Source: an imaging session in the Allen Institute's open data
# A wandering eye passes new pictures from cell to cell in mouse visual cortex

On the day this mouse first saw eight new photographs, its visual cortex seemed to be learning them. One neuron answered a picture in the opening minutes and then fell nearly silent. A second took over and peaked at 18 minutes. A third, silent at first, was responding strongly near the end. More than half of the well-driven cells halved or doubled their response within the hour.

Much of this turnover probably had a simpler cause than learning. The mouse ran harder as the hour went on, and its eye crept about 10 degrees sideways. The cells were so particular about where a picture fell on the retina that a few degrees could switch them on or off. Beneath that exchange of cells lay slower changes that the eye does not explain.

## The circuit and the experiment

Excitatory neurons in layer 2/3 of primary visual cortex (V1) receive signals from the eye by way of the thalamus and layer 4, and send their output to higher visual areas. Each responds to particular features in a small patch of the visual field, its receptive field. Inhibitory neurons and inputs related to movement and arousal adjust how strongly it responds.

Here 156 of these cells, 175 µm deep, were imaged in one four-month-old male mouse. They carried the calcium indicator GCaMP6f, which brightens when a cell fires. A response means the brightening after a picture, with the glow of the surrounding axons and dendrites (the neuropil) subtracted. Calcium events, the sharp rises that mark firing, provide a second measure. They began about 80 ms after picture onset and peaked by 150 ms.

The head-fixed mouse was free to run on a disc. A picture flashed for a quarter of a second every three quarters of a second, and licking when it changed earned water. Occasional flashes were omitted. The mouse had learned the task with other pictures.

It was an impatient performer, and cut short 89% of its 963 trials by licking early. Each early lick postponed the change, so the hour held only 91 changes. A block of one repeated picture lasted a median of 28 seconds and up to three minutes. These long blocks show each cell facing the same picture from many eye positions.

Eye angles below rest on an assumed eye size and could be off by about a third. Measurements come from this session, and other work and guesses are marked as such.

## 1. Responses sink and rebound with each stop to lick

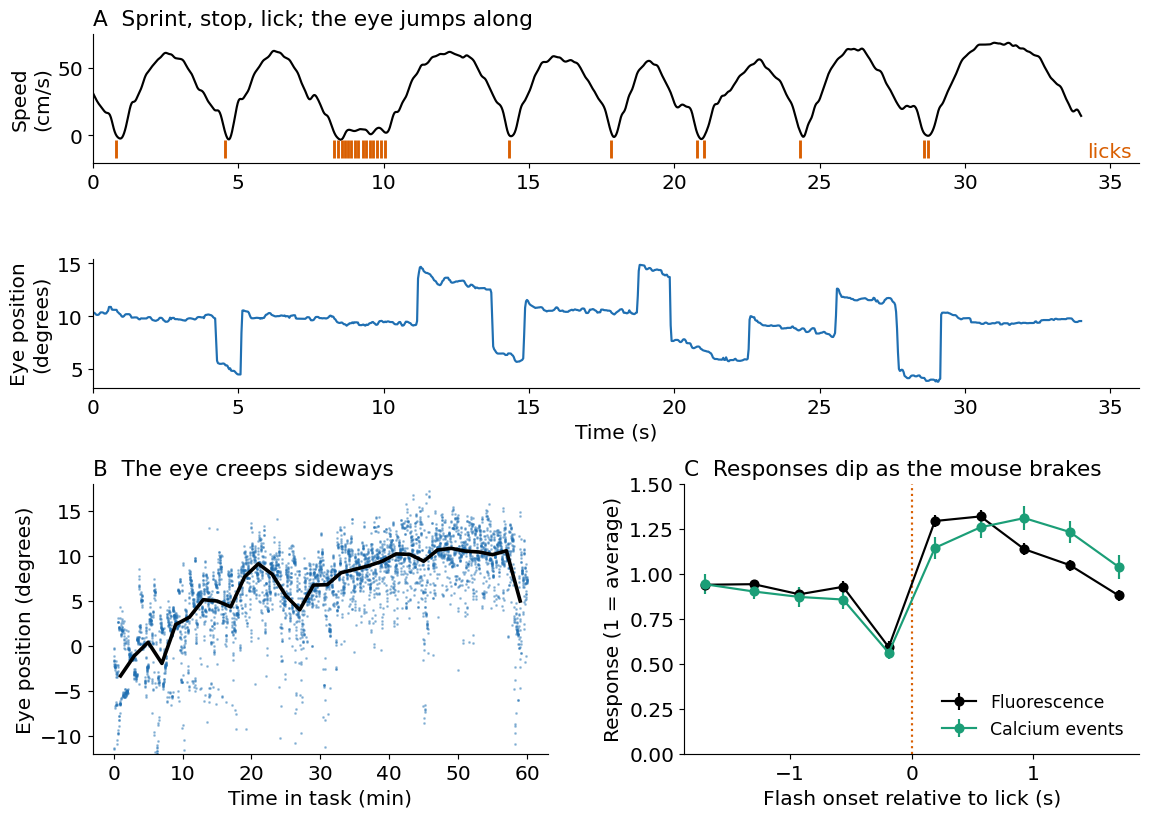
The mouse sprinted, braked, licked and sprinted again, 971 times, with a median period of 3.7 seconds (panel A). The rhythm did not need the pictures. In the two minutes of blank screen after the task, licks kept coming about every 4 seconds. The flashes did set its fine timing: 64% of unrewarded bouts of licking began 0.3 to 0.55 seconds after flash onset, twice the chance share.

The eye was tied to this routine. It made 888 jumps, or saccades, with a median size of 6 degrees. Of the jumps in one direction, 95% came as the mouse sped up. Average speed rose from 15 to 32 cm/s over the hour, and the eye settled ever further in that same direction (panel B). Across blocks, speed and eye position correlated at 0.84.

The cells followed the rhythm too (panel C). A flash arriving just before an unrewarded lick, as the mouse braked, evoked 0.59 times the average response. A flash arriving just after, as it set off again, evoked 1.31 times the average. Calcium events agreed, at 0.56 and 1.19. Of the 85 well-driven cells defined below, 77 swung in this direction. Full sprints gave only average responses (0.97), and pupil diameter differed by 2% or less between braking and setting off.

The dip is the firmer half of this swing. More than half of the overshoot in fluorescence came from a darker starting level after the lick. On flashes with no saccade nearby, events still dipped to 0.47 but recovered only to 0.91, the same as in a sprint.

Part of the swing needs no picture. On 44 omitted flashes at these moments, about half of it remained in fluorescence and a quarter in events. This could be movement-related activity or artefact, since the brain shifted about 2 µm at each stop. But the swing was four times larger for a cell's preferred picture than for other pictures, as expected if visual input is being scaled.

Running is known to strengthen V1 responses. One proposed route is through VIP interneurons, which inhibit other inhibitory cells, although that account is incomplete during visual stimulation (Dipoppa and colleagues, Neuron, 2018). Here responses changed within a second, but braking and licking came together, so either could cause the dip.

## 2. A few degrees of eye position decide which cells answer

Most cells, 122 of 156, distinguished among the pictures better than shuffled blocks allowed. Of these, 85 brightened by more than 2% on average to their best picture. These are the well-driven cells. They were choosy: in held-out blocks, the second-best picture evoked only 27% of the best response.

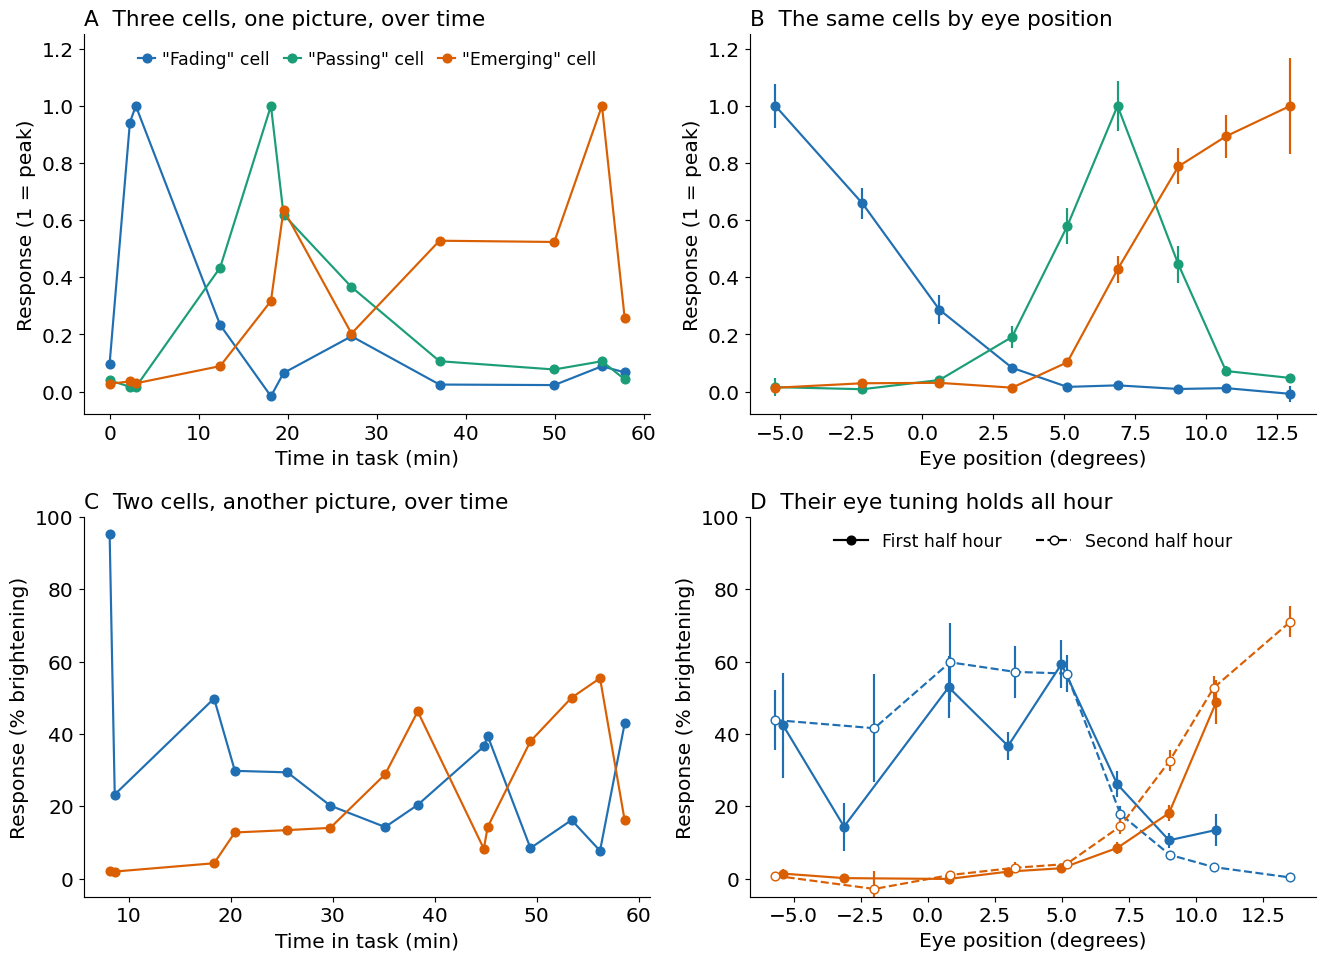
Even the best picture often worked only from certain eye positions. The three cells of the opening paragraph, which seem to take turns in time (panel A), have three different preferred eye positions (panel B).

Two cells that shared another picture show that the dependence is reversible (panels C and D). One seemed to emerge during the hour. Yet with the eye near its starting range, it brightened by only 2% in the first half hour and 4% in the second. With the eye beyond 10 degrees, it brightened by 49% and 57%. Its partner did the opposite. When the eye swung back around minute 45, the two cells traded places again.

These are among the clearest cases, but the effect was common. Eye position shaped the response within blocks in 51 of the 85 cells, and in 25 of the 30 strongest, after allowing for speed, pupil size and repetition. Among those 51, moving a median of about 3 degrees from the best position halved the response. In held-out blocks, eye position explained on average 12% of a cell's flash-to-flash variation, and 68% in the best case. Running speed explained 4%, repetition and elapsed time 2% each, and pupil size nothing.

The cells carried little general signal of eye position. Their joint activity tracked it while a given picture was showing (correlation 0.49), but the same readout largely failed on other pictures (about 0.1). Arousal and brain movement are unlikely causes. Cells sharing one picture often preferred opposite eye positions, and allowing for measured shifts of the brain left the tuning in place.

The probable mechanism is retinal. A small rotation slides an edge into or out of a receptive field, and the firing threshold sharpens the result. Receptive fields were not mapped, so this remains an inference. It would also explain some apparent shared noise. Cells that liked the same picture and similar eye positions fluctuated together (correlation 0.15 in separate blocks), while those with opposite eye preferences did not (−0.01).

## 3. The creeping eye accounts for about three fifths of the drift

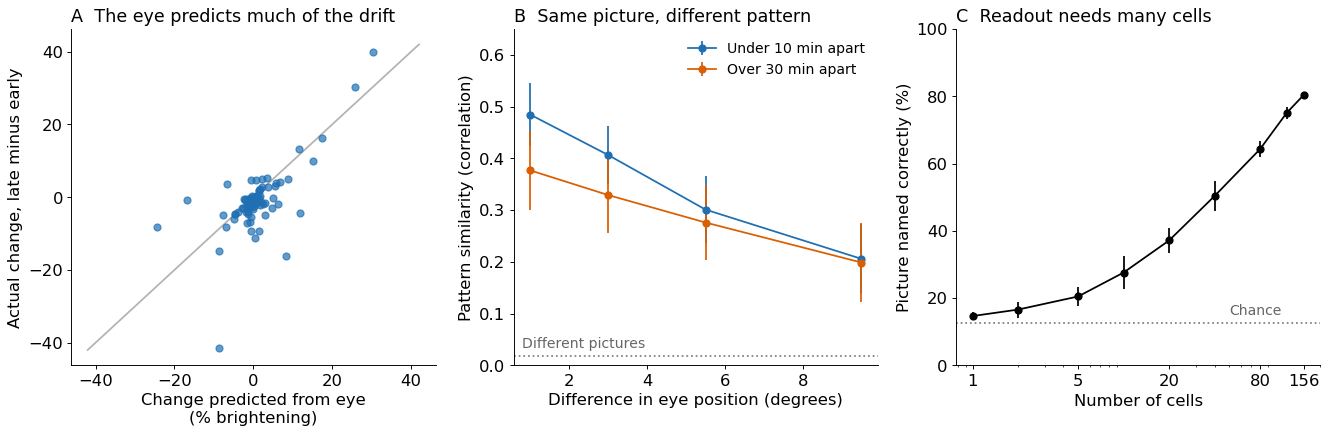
Between the first and last 20 minutes, 29 of the 85 cells lost at least half their response and 17 at least doubled it. If the eye is responsible, a cell's reaction to brief eye movements within blocks should predict its fate over the hour. It did, with a correlation of 0.69 across cells (panel A; 0.53 by rank). The predicted direction was right for 15 of the 17 rising cells and 21 of the 29 fading ones.

The population pattern behaved in the same way (panel B). Two viewings of a picture less than 10 minutes apart correlated at 0.48 if eye position matched within 2 degrees. They correlated at only 0.21 if it differed by 7 to 12 degrees. Different pictures correlated at 0.02. Allowing for eye position removed 63% of the decline in similarity with time, or about half if weak and strong cells counted equally. Allowing for speed and pupil size removed 13%. Cells slipping out of focus seem an unlikely cause, because changes in resting brightness did not predict changes in response (rank correlation 0.13).

The eye does not explain everything. At matched eye position, viewings more than 30 minutes apart still fell to 0.38. One picture's pattern barely depended on the eye (0.69 against 0.65), and the most strongly driven cell faded far more than its eye tuning predicted. The remainder could be plasticity, vertical eye movement or small changes of focus.

Behavioural state is known to contribute to such "representational drift" (Sadeh and Clopath, eLife, 2022). This session points to a specific route. A change in running goes with a change in where the eye points, and so in what the cortex receives.

## 4. Each picture drives a few scattered cells

Each picture drove only 9 to 22 cells above 2% brightening, so a readout that samples cells at random needs many of them. A linear readout tested on held-out blocks named the picture from one flash 28% of the time with 10 random cells, 50% with 40 and 80% with all 156 (panel C above). Chance is 12.5%. Ten strongly selective cells, chosen in separate blocks, already reached 65%. Across all cells, calcium events alone gave 70%. The neuropil alone gave 75%, so the surrounding fibres carry picture information too.

A readout could inherit the cells' dependence on the eye. Built on the usual eye positions of the second half hour, it scored 80% there. It scored 48% on 119 flashes from the same period when the eye had returned to its starting range. Yet the picture was still represented, because a readout built on all eye positions scored 76% on such flashes.

Neighbours had little in common. Picture preferences correlated at 0.05 for cells within 50 µm and 0.03 for cells over 200 µm apart, a difference within chance. Flash-to-flash fluctuations correlated at 0.03 within 25 µm and about 0.01 beyond 50 µm. This fits the known intermingling of feature preferences in mouse V1.

The quiet cells were mostly healthy and visual. Of the 71 that the pictures drove weakly or not at all, 55 responded reliably to a film shown afterwards. Eight pictures probably just missed their features.

## 5. Adaptation builds for half a minute, and a gap or saccade partly lifts it

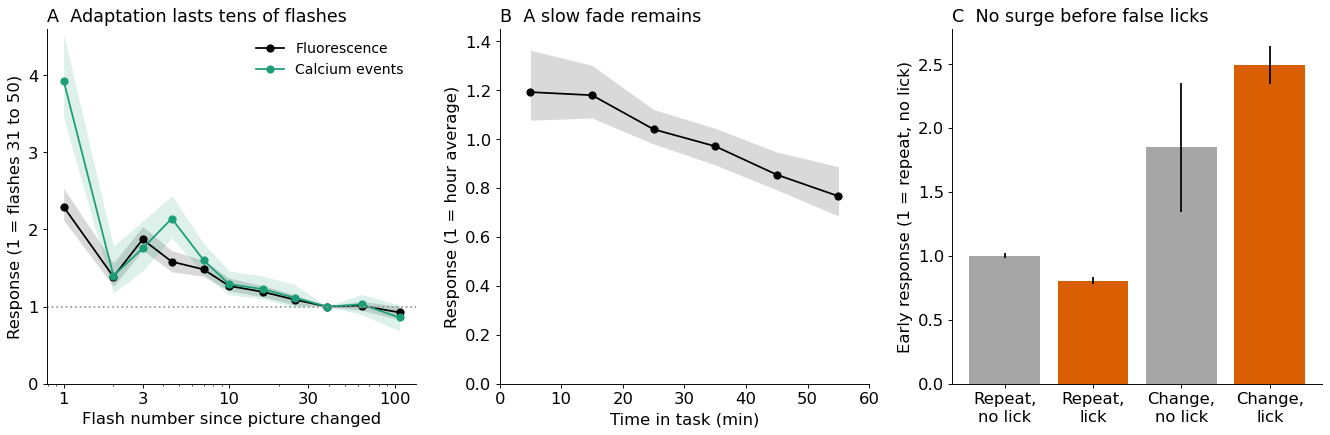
The first flash of a changed picture evoked 2.3 times the response reached after 31 to 50 flashes, or 3.9 times in calcium events (panel A). The long blocks exposed a slow tail. With eye position, speed and pupil allowed for, the response was still 1.5 times that level at flashes 6 to 8 and 1.2 times at flashes 13 to 20. It levelled off after roughly 30 flashes. The notch at the second flash coincides with stopping to drink and was shallower on missed changes, so it is probably not pure adaptation.

Adaptation belonged to the picture and wore off in its absence. Responses that had sunk to 0.9 of a picture's average by the end of a long block were back at 1.9 on its return. Longer absences tended to give larger responses (rank correlation 0.2 to 0.3). How long the preceding, different picture had been shown made no difference (0.05).

Brief interruptions also helped. After an omitted flash, the next response gained about 40% of an average response once behaviour was allowed for. A plain before-and-after comparison gave less: 30% in fluorescence and an unreliable 17% in events. The gap itself excited only 3 cells, about the number expected by chance.

A saccade of more than 4 degrees between flashes raised the next response by 23% (95% interval 10 to 34%) and doubled its calcium events. Saccades on a blank screen also caused a short burst, so some of this may be a movement signal. But the gain was concentrated in cells that preferred the current picture, at 2.0 percentage points of brightening against 0.1 in the other well-driven cells. It also depended on where the eye landed. The response rose by 43% at a fresh position, and by only 2% near one used in the previous five flashes.

A plausible mechanism is weakening of recently used input synapses. A gap would let them recover, while a new picture or a new eye position would recruit rested ones. Inhibition specific to the picture could have the same effect.

## 6. A slow fade remains after the eye is accounted for

With eye position, running, pupil size and repetition allowed for, the population response fell by 36% from the first ten minutes to the last (95% interval 22 to 47%; panel B above). The unadjusted fall was 31%, and the neuropil response fell similarly. Bleaching is unlikely, since overall fluorescence rose by 2%. Among well-driven cells viewing their best pictures, the fade was clear only after adjustment, apparently because eye position and running had been favouring some of them.

Background firing showed no clear matching decline. Events between flashes were as frequent in the last ten minutes as in the first. Spontaneous events on the blank screen were roughly halved after the task, but the mouse then spent half its time sprinting, when such events were scarce. At matched speeds the fall was 15%, within chance.

In this task, familiar pictures are known to evoke less activity than novel ones (Garrett and colleagues, eLife, 2020), and the fade may be the start of that process. But exposure to a given picture could not be separated from elapsed time. A general weakening of visual responses therefore fits as well as a memory for these pictures.

## 7. False licks do not follow a false change signal

Adaptation gives the circuit a simple change detector, because total activity surges when the picture is replaced. Within 230 ms, summed activity ranked a change above a repeat 85% of the time using all cells and 72% using 20, against a chance level of 50%. The median rewarded lick came later, at 410 ms.

The mouse did use vision. About 3 to 5 seconds after its last lick, it licked to 88% of changes. But it also licked to 50% of repeats, and to 48% of 23 omitted flashes, when nothing appeared at all.

If those errors arose from chance surges in V1, the cells should have been unusually active before them. They were less active, at 0.80 times their response to ignored repeats, compared with 2.5 times for detected changes (panel C above). The shortfall disappeared once braking and the other behaviour were allowed for. Running before the flash predicted a false lick better than the pattern across cells did, ranking the cases correctly 83% of the time against 67%. The mouse was often already stopping before the picture appeared.

Two natural tests of the surge idea were less clear. Flashes after an omission and after a saccade, both enhanced in V1, were each about 20 percentage points more likely to draw a lick. With running allowed for, the omission effect held, at 16 points. The saccade effect shrank to 3, give or take 10, because saccades often came when the mouse was already slowing. One guess is that later circuits discount surges that follow the animal's own eye movements.

The 12 missed changes evoked 1.8 times the repeat response, too few trials to distinguish them from detected ones. Seven fell in episodes of very wide pupil and slow running that made up only 4% of the task, which suggests the mouse was otherwise occupied.

## What this patch of cortex does

These cells appear to report which features currently lie on their part of the retina, and to stress whatever has just arrived. Movement reaches them in two ways. Their responses dip at each stop to lick, and running goes with eye shifts that select which cells respond. In this mouse, a stable cell and a slowly turning eye could look just like a cell learning a picture. The picture itself is not lost as it passes from cell to cell. Pooling the cells that answer at different eye positions was enough to name it, and areas further along the pathway may do the same.

